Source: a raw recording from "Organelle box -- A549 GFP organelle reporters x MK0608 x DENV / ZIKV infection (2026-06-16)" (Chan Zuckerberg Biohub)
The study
Live human lung adenocarcinoma cells (A549), each well carrying one GFP organelle marker and one mCherry virus reporter, are filmed with or without dengue or Zika infection, in DMSO or MK-0608, an inhibitor of viral genome replication.

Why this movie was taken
It is one of 16 fields of well C1, dengue infection with DMSO (vehicle). Companion wells with this marker are uninfected with DMSO, uninfected with MK-0608 (30 µM), and dengue-infected with MK-0608. Fields of one well may overlap and are not independent. Top left: GFP-SEC61B (endoplasmic reticulum), maximum projection that may not span the whole cell depth. Top right: label-free phase, one plane. Bottom left: mCherry pAL40, a dengue infection sensor; from general knowledge, not the record, such sensors are anchored in the ER and enter the nucleus when cut by the viral protease. Bottom right: merge, GFP green, mCherry magenta. Spinning-disk confocal, 0.353 µm per pixel, gamma 0.7, brightest parts can saturate; no bleaching, drift or focus correction. Four frames, 0, 6, 12 and 18 h after the first, which was a few hours after virus addition (dose not given). Cells may move, divide or detach unseen between frames.

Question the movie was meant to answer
Do the distribution of the ER marker and of the dengue sensor change over 18 h in infected, vehicle-treated cells, and if so, when and in which cells?

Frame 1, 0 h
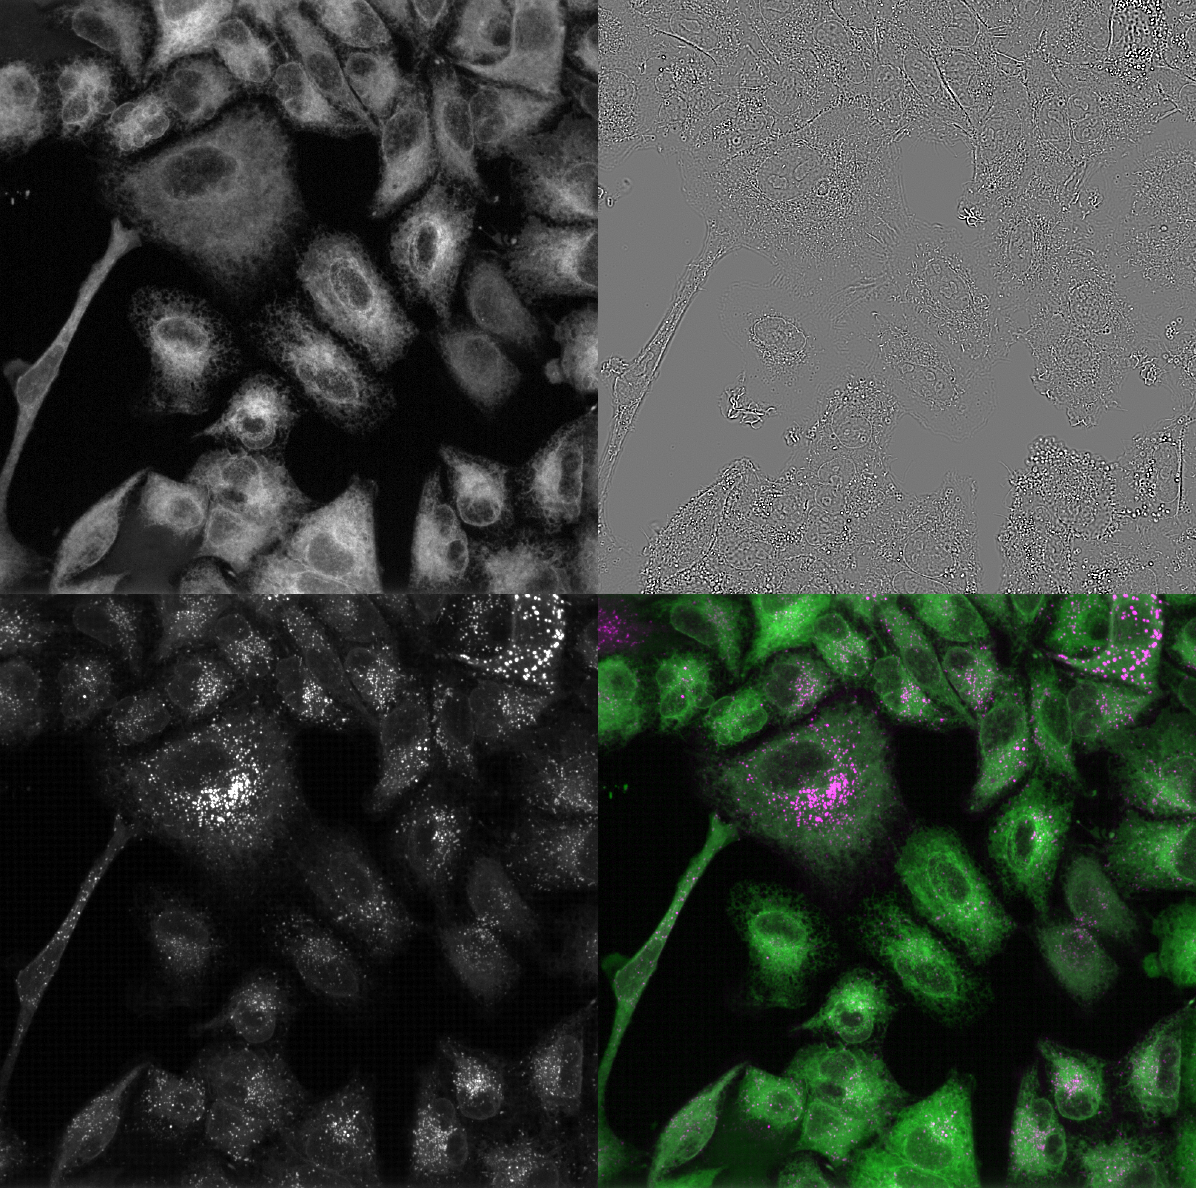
These A549 cells carry the machinery dengue depends on: the ER, where the viral polyprotein is made and cut, and whose membranes the virus remodels to house genome replication. GFP-SEC61B, a subunit of the protein-translocation channel, marks this membrane system from the nuclear envelope to the peripheral tubules. The mCherry sensor probably sits on the same membrane until the viral NS2B-NS3 protease cuts it, freeing the reporter to enter the nucleus. Nuclear mCherry would therefore report viral protein made and active inside a cell, rather than virus merely bound or taken up.

A few hours after virus addition, the ER looks ordinarily organised. Spread cells show a rimmed nucleus, dense perinuclear ER and a lacy network at their thin margins, with no obvious compact ER mass of the sort reported late in dengue infection. Several nuclei are already lobed or notched, as they are in the uninfected wells, so irregular nuclear shape belongs to these cells before any visible viral effect. The sensor gives a weak cytoplasmic signal plus bright puncta, and no nucleus clearly stands out above its cytoplasm, so protease activity is not yet evident. The puncta, densest beside the nucleus of one very large, flat cell, are probably reporter accumulated in lysosomes or aggregates; uninfected cells carry them too, so they do not report infection. Cells already differ widely in reporter level, so each is best judged by its own nuclear-to-cytoplasmic balance.

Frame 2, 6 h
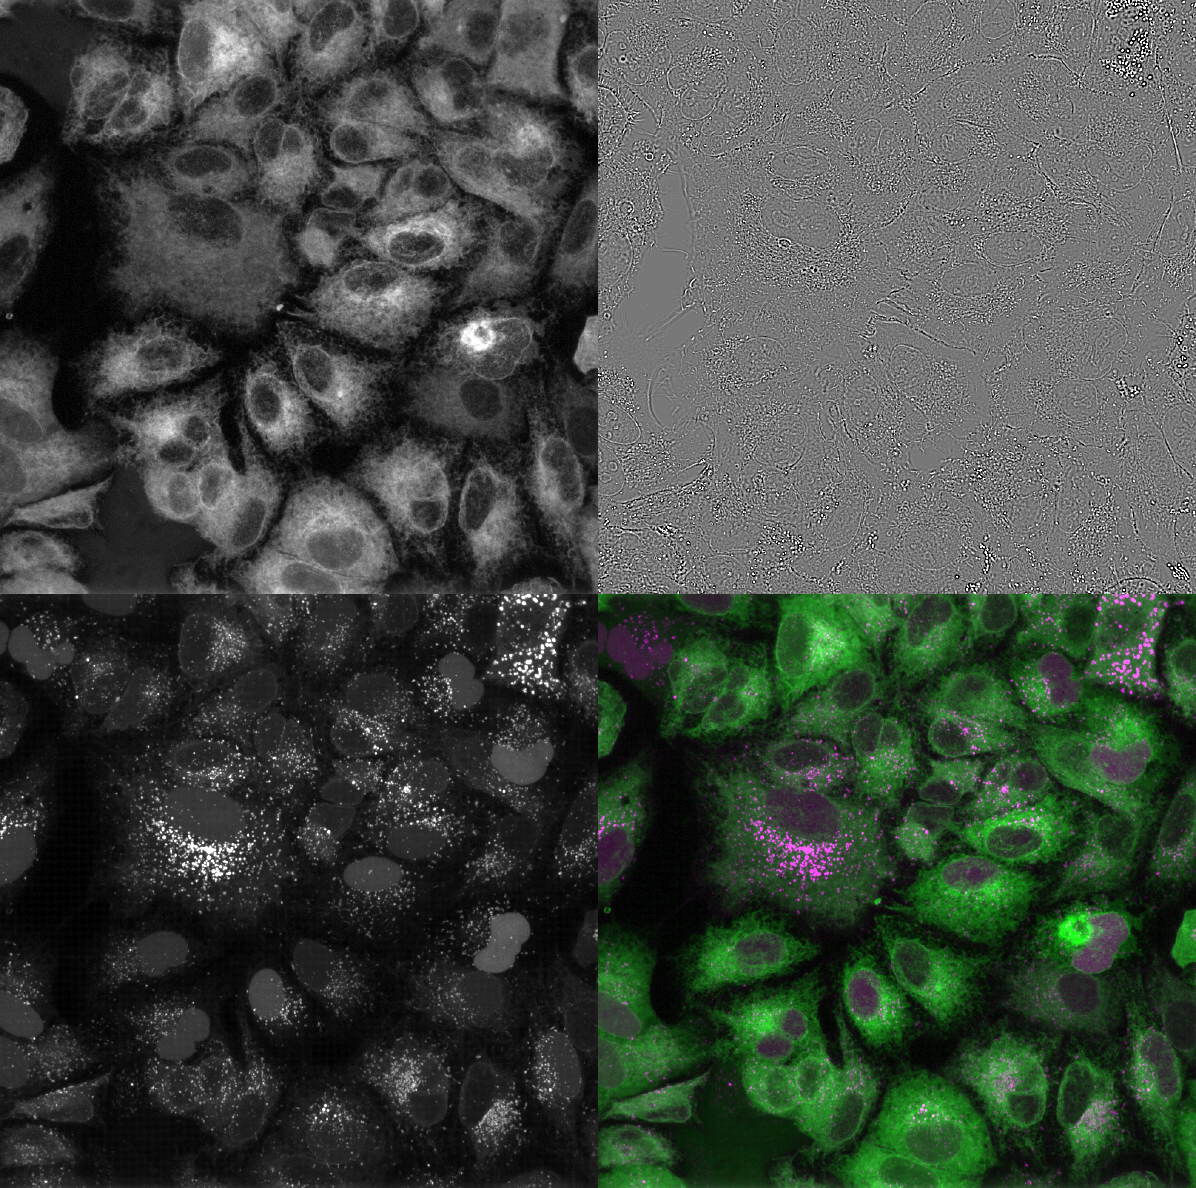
The dengue protease is now probably active in a subset of cells: the sensor fills some fifteen nuclei, at very different strengths, while neighbouring nuclei remain dim. The very large flat cell can be followed: its nuclear sensor was about 0.6 times that of the nearby cytoplasm at 0 h and is now about 1.7 times. This fits cleaved reporter being released from the ER and imported, after incoming genomes were translated; in another ER-anchored reporter, nuclear entry began about 8 h after dengue infection (PMC9640912). Uneven timing or dose of infection probably explains the cell-to-cell spread. Puncta persist in cells with and without nuclear signal, so they do not track this response.

The ER stays reticular in most sensor-positive cells, so cleavage seems detectable before gross remodelling. One exception has among the strongest nuclear signals and a compact, ring-like SEC61B mass beside its indented nucleus, possibly ER gathered around a replication site, though SEC61B alone cannot show that. The indentation itself is weak evidence, because nuclei of this shape were present at 0 h. The cells have also spread and moved into the gaps, so most cannot be matched individually to 0 h.

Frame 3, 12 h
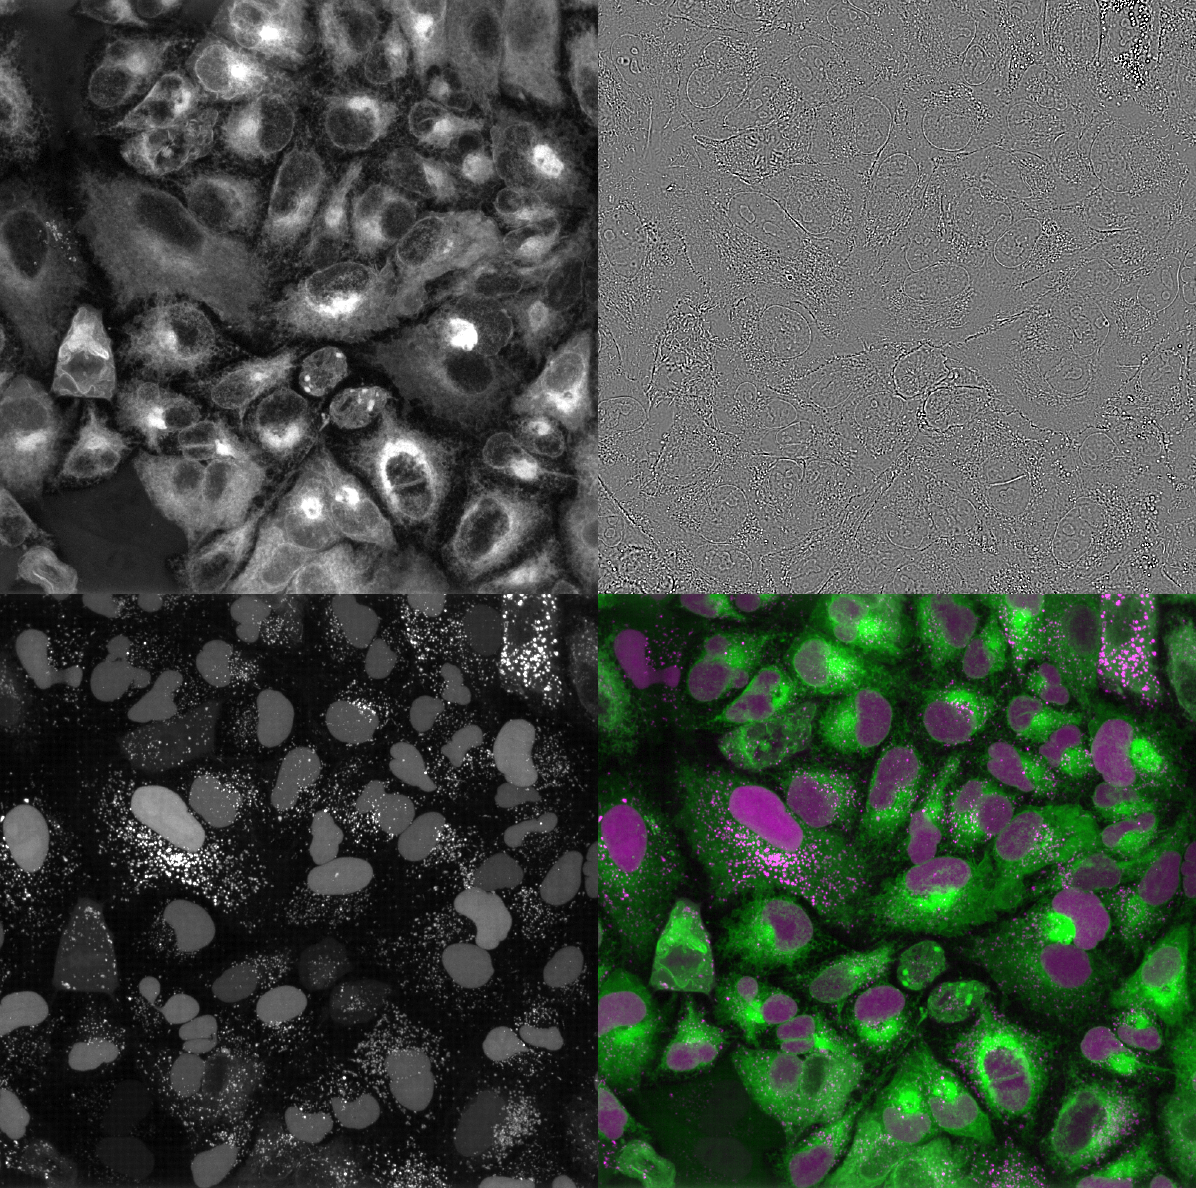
Dengue protease activity now appears to have reached most of the cells. Cleaved sensor fills the large majority of nuclei, including many that were dim at 6 h. So soon after virus addition, this probably reflects delayed first-round infections more than spread by progeny. In the dengue-infected MK-0608 well, sensor also enters some nuclei by 12 h, but fewer and generally more weakly; protease made from incoming genomes could explain this, while full replication speeds the response.

The ER is now reorganising too: in many sensor-positive cells SEC61B concentrates in a mass beside the nucleus, while peripheral ER is thinner. At the same time, ER stays mostly reticular in the uninfected and MK-0608 wells, so this change depends on infection and probably on genome replication, though ER stress following replication could contribute. Many masses sit in nuclear indentations, but such nuclei were present from the start. One elongated cell, probably traceable from 6 h, had sensor in its nucleus while its ER was still reticular and now has a dense perinuclear crescent, supporting cleavage before remodelling.

The link is not strict. The very large flat cell has one of the strongest nuclear signals but diffuse ER, so nuclear brightness probably also reflects reporter supply. Lack of nuclear enrichment does not always mean lack of infection. One cell with sensor spread throughout has rod-like bodies arranged radially in phase and no intact nuclear outline, so it is probably in mitosis, when nuclear reporter would disperse. Two rounded neighbours with clumped SEC61B and diffuse sensor may be dividing or dying.

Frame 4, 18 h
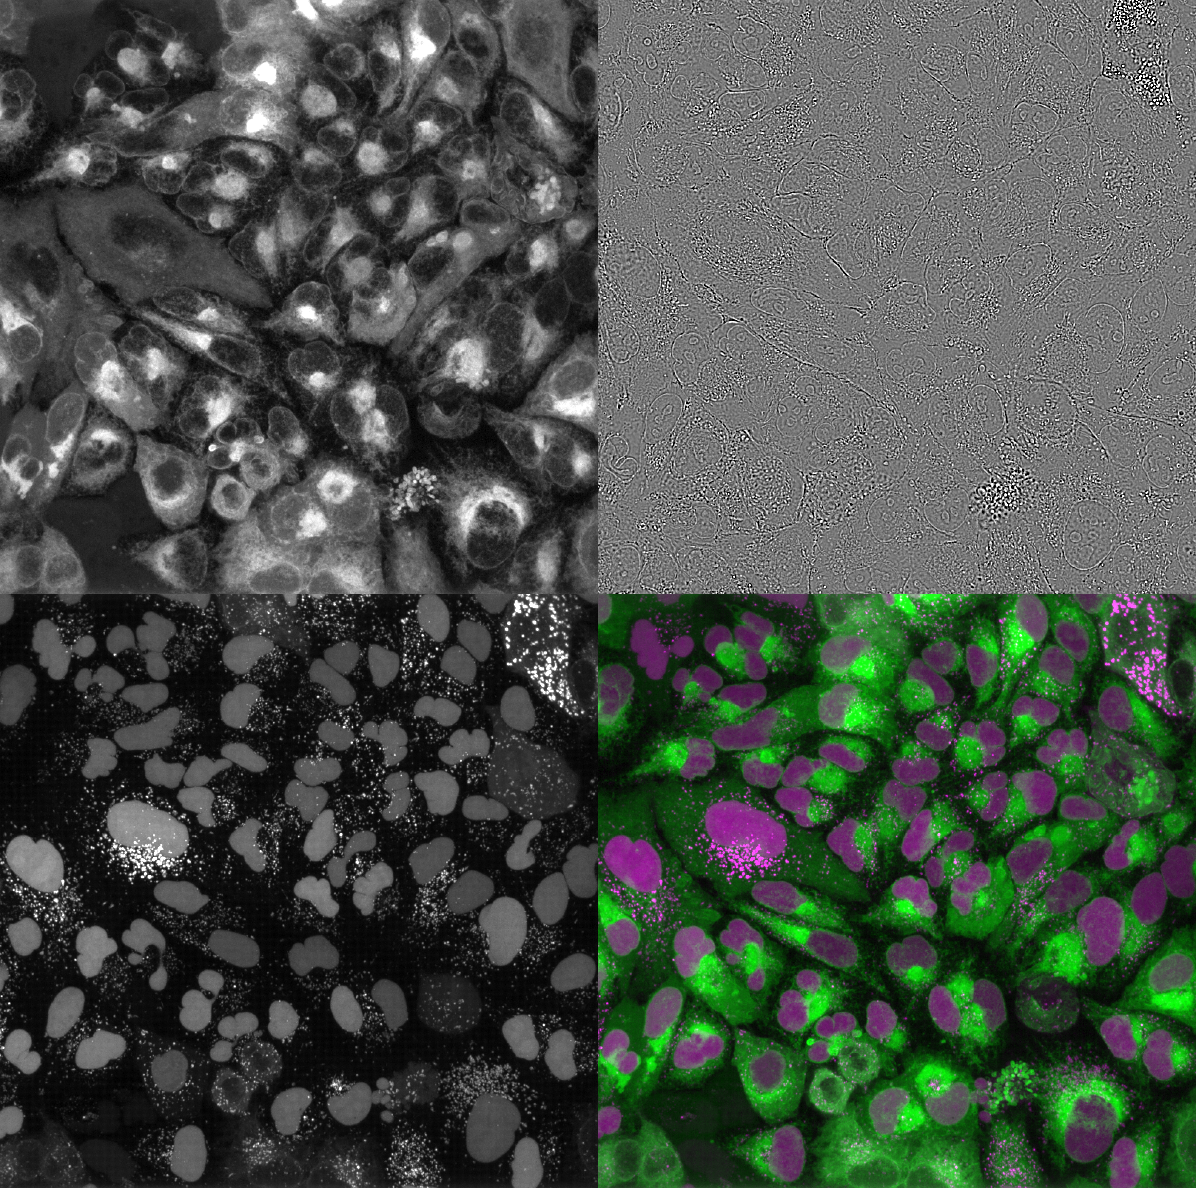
Dengue-associated ER remodelling is now widespread, catching up with the protease signal that already filled most nuclei at 12 h. In most sensor-positive cells, SEC61B forms a compact mass beside the nucleus, while the peripheral ER is faint. The uninfected wells keep reticular ER and exclude sensor from nuclei. In the dengue-infected MK-0608 well many nuclei now hold sensor, yet most ER is still a network. Protease activity therefore does not suffice for collapse on this timescale; remodelling probably needs genome replication or the larger load of viral protein it supplies.

The compact mass often lies in the concavity of a kidney-shaped or multilobed nucleus. Such nuclei occur in uninfected and MK-0608-treated cells too, so the movie does not show that the mass deforms them; it may settle into an existing hollow. In A549 cells infected with Zika or West Nile virus, replication membranes gather at the microtubule-organising centre in an aggresome-like response (PMC13288479); dengue may do something similar here.

The very large flat cell still has a strongly labelled nucleus but diffuse ER, so six more hours have not brought visible collapse. A few cells still lack clear nuclear enrichment, perhaps uninfected or late.

Some cells are probably dying: one is a granular, fragmented remnant with clumped SEC61B. A few others are rounded or have diffuse sensor; some are probably mitotic, since the sensor would disperse when the nuclear envelope opens. Nuclei are more crowded, consistent with division or migration.

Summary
Dengue translates its polyprotein at the ER, where its protease should also cut the ER-anchored sensor, releasing mCherry to the nucleus. At 0 h, the SEC61B-labelled ER was reticular, no nucleus clearly stood out in the sensor channel, and some nuclei were already lobed. By 6 h, some fifteen nuclei held sensor at varying strengths, while the ER stayed reticular in most of these cells. By 12 h, most nuclei were sensor-positive, and many cells had SEC61B concentrated beside the nucleus. By 18 h, this compact mass, with faint peripheral ER, was widespread. The population therefore probably passed from protease activity to ER reorganisation, with individual cells out of step. Uninfected fields showed neither change. MK-0608-treated infected fields showed later, patchier nuclear sensor and mostly reticular ER. Remodelling therefore probably needs genome replication or the viral protein it supplies, with ER stress a possible contributor. The cell layer filled in through 18 h despite these changes. A few fragmented or rounded cells suggest limited death, though some rounded cells, and some with diffuse sensor, were probably mitotic.

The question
Yes, both distributions change. The sensor shifts first, from cytoplasm to nucleus in a subset by 6 h and in most cells by 12 h. ER condensation is exceptional at 6 h, common at 12 h and widespread at 18 h, mainly in sensor-positive cells. The very large flat cell is an exception, with strong nuclear sensor but diffuse ER at 12 and 18 h. The movie answers when and in which classes of cell clearly, but in which individual cells only partly, because six-hour gaps prevent most tracking. The uninfected fields tie both changes to dengue. The MK-0608 fields separate them: at 18 h many treated nuclei hold sensor, but compact ER covers far less area than in the DMSO fields. Only two fields from one MK-0608 well were compared, so replicate wells are still needed.

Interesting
1. The ER mass often lies in a nuclear concavity at 12 and 18 h, and some masses are ring-like. Lobed and notched nuclei also occur at 0 h and in uninfected wells, so the mass may occupy an existing hollow rather than make it. It may form at the centrosome: in A549 cells, Zika and West Nile replication membranes cluster at the microtubule-organising centre and need microtubules to do so (PMC13288479), whereas live imaging of Zika replication compartments found movement independent of microtubules (PMC10754076). Test with centrosome and lamin labels, frequent imaging and early microtubule depolymerisation.

2. The cell with the compact ER mass at 6 h is probably still present at 12 h beside the same neighbour. Collapsed ER may thus be tolerated for hours. The neighbour's nucleus was already about 1.7 times its cytoplasm at 6 h and about 12 times at 12 h, so it was probably infected before 6 h, which argues against infection passing between them during this interval. Confidence is moderate for identity. Test with short-interval tracking plus death and viral-antigen markers.

3. One cell loaded with large, bright puncta keeps them from 0 to 18 h, with nuclear sensor steady at about 0.7 times the cytoplasm, while neighbours convert. Puncta-rich cells also occur without infection. It may be uninfected, or its reporter may be sequestered from the protease. The persistence is fairly certain, the explanation a guess. Test with lysosome labelling and NS3 or double-stranded RNA staining.

